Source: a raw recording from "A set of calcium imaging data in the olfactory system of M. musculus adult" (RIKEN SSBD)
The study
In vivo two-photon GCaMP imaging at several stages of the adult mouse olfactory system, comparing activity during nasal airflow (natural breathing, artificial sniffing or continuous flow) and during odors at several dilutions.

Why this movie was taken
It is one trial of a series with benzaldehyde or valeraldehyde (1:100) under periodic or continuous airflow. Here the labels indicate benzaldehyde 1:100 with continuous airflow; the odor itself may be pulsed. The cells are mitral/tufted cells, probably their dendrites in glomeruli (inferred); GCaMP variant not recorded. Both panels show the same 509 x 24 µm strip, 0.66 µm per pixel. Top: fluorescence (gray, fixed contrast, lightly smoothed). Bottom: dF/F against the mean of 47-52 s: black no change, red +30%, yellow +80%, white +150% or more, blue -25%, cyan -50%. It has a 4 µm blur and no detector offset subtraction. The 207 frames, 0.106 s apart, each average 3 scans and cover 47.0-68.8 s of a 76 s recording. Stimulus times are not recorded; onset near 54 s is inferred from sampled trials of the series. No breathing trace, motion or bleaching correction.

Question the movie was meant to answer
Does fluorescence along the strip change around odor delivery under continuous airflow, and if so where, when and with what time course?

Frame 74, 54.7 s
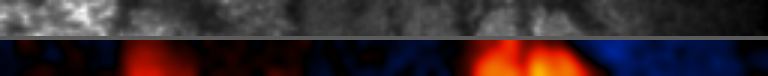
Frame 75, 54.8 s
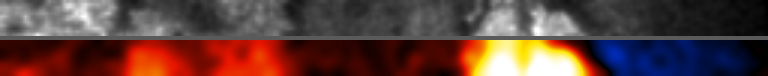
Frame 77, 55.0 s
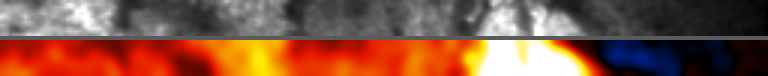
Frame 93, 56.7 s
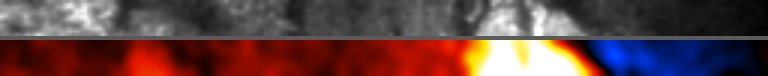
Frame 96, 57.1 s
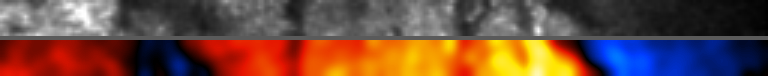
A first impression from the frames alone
Glomerulus-specific delays repeat over ten 0.6 s bursts, nearly in antiphase, under continuous airflow. Seen: the early patch and pair peak together. The brightest glomerulus rises before the central group, and the central group peaks about 0.3 s after the pair on each cycle, about half a period. At onset the lag was nearer 0.2 s. Established: mitral/tufted latency normally spans the sniff cycle and depends on receptor affinity and concentration. Inference: with steady airflow the timing code survives on odor pulses alone, and a half-cycle lag makes fixed latency look like alternation. The apparent growth of the lag from onset to later cycles could mean the phase is being set by the circuit (rebound, inhibition) and not by latency alone.

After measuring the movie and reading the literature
One glomerular group's pulse delay depends on odor
In two of two benzaldehyde trials under steady airflow, one central group of patches in the mouse olfactory bulb brightened about 0.3 s after its neighbours on each 0.6 s burst, whereas in two of two valeraldehyde trials the same group brightened almost together with them.

What could not be tested comes first: odor timing is unrecorded, pulse interval never varies, sensory input was not imaged, and the probable source paper was not available. Cause and mechanism are therefore inferred, and all counts come from one field.

The delays are real. After about 54.7 s the glomeruli brighten in ten bursts 0.6 s apart, with almost no such rhythm beforehand. Relative to the pair, the early patch leads by about 20 ms, the brightest glomerulus lags by about 180 ms and the central patches by about 290 ms, nearly half a cycle. A second benzaldehyde trial gives the same means to within about 10 ms although its response starts 0.36 s later. Pixels that never approach clipping give the same central lag. Sideways motion at the burst period is below 0.2 px, by a method that recovers a known 1 px shift. Averaging three scans into a 0.106 s frame blurs all regions alike and cannot make a 290 ms difference, though it limits the 20 ms lead. The excerpt covers the whole response, and the strip is shown without projection.

Odor matters for the central group: its lag is 220-337 ms in 18 of 18 benzaldehyde windows (two trials) and -8 to +36 ms in 18 of 18 valeraldehyde windows (two trials). This is one of three late groups. The glomerulus at x 222-288 is late with both odors, and the bright one is nearly silent with valeraldehyde. The odors were apparently run in blocks.

The interpretation holds in part. Repeatable relative timing occurs without rhythmic airflow, if odor is pulsed as inferred. A fixed latency is enough to look like alternation: central follows the patch by about 0.3 s, by peak, from the first burst. Yet the lag is not strictly constant; in movie 25 it falls from 329 to 220 ms. The suggested growth is one step between bursts one and two, which then reverses. By peak it comes partly from the pair's own short first interval. By half-rise the late glomeruli do start 97-152 ms early on burst one, beyond the 2-30 ms of simulated overlap; the central lag in valeraldehyde trial 29 changes the other way. Inhibition, adaptation, the odor profile and a response to pulse offset remain open.

Latency that depends on glomerulus and odor is established, most closely in juxtaglomerular cells (PMC6397951) and in glutamate onto mitral/tufted dendrites (PMC8059884). Continuous clean airflow abolishing the slow rhythm is also known (PMC3027679). Iwata, Kiyonari and Imai 2017 (cited), the likely source, is titled for this topic. The finding is sound but ordinary; only its setting adds to what I opened.

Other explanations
1. Clipping or display artefact: <1%. AGAINST: same lags from never-clipped pixels.
2. Lateral motion at 0.6 s: <2%. AGAINST: 0.03-0.18 px at the burst period with a working 1 px control. Depth motion untested, but would have to reverse with odor.
3. Circuit alternation (inhibition then rebound half a cycle later): about 10%. FOR: lag near 0.48 cycle; half-rise step from burst 1 to 2. AGAINST: central already follows the patch by about 0.3 s (peak) on burst 1; bright sits at 0.30 cycle; pair is just as active with valeraldehyde, yet central fires with it.
4. Central responds to benzaldehyde pulse offset: about 10%. FOR: a 0.3 s delay could equal pulse length, which is unknown. AGAINST: threshold crossing only 0.17-0.19 s after the pair on burst 1.
5. Residual breathing or pump rhythm: <3%. AGAINST: none before odor in continuous trials; the same fit finds it in periodic movie 31 (R2 0.57-0.94).
6. Slow-rise kinetics: contributes, but onset threshold is also late.
7. Slow change of animal state or odor delivery between the two odor blocks: about 5%. AGAINST: pair and patch keep their order and both pairs of trials agree.

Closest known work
Nearest: PMC6397951 (Homma 2019; passages opened): juxtaglomerular cells have glomerulus-specific onset latencies spread over about 150 ms, and different odors can give different latencies in the same glomerulus. Same principle; differs in cell type, stimulation over a single breath, and smaller range. Left as new is only the setting: steady airflow, repeated 0.6 s bursts, a lag near half a cycle.
PMC8059884 (2021; passages opened): glomerulus- and odorant-specific glutamate dynamics onto mitral/tufted dendrites, consistent over repeated inhalations; cites Iwata 2017 among papers on glomerulus- and odorant-specific sensory latency. Inhalation-driven.
PMC6597857 (2019; passages opened): diverse latency and time to peak of mitral/tufted calcium under artificial inhalation.
PMC3027679 (2011, rat; passages opened): continuous deodorized airflow gives no slow bulb rhythm, matching the flat pre-odor traces.
PMC8127944 (2021; passages opened): glomerular mitral/tufted responses follow plume dynamics; no per-glomerulus delay in the passages read.
PMC5684307 (2017; passages opened): primacy model with affinity-defined recruitment.

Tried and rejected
Clipping as the source of the lag. Lateral motion (with a positive control, replacing the invalid pair registration of). A fixed acquisition clock (onset differs by 0.36 s between trials with lags kept). Growth of the lag as evidence for circuit-set phase: one step, dependent on reference and on peak or half-rise, then reversed. Linear overlap as full cause of the half-rise step (2-30 ms). Movie 27 as periodic match (different field). Checks failed in whole or part and were rerun as 22, 21, 30 and 39.

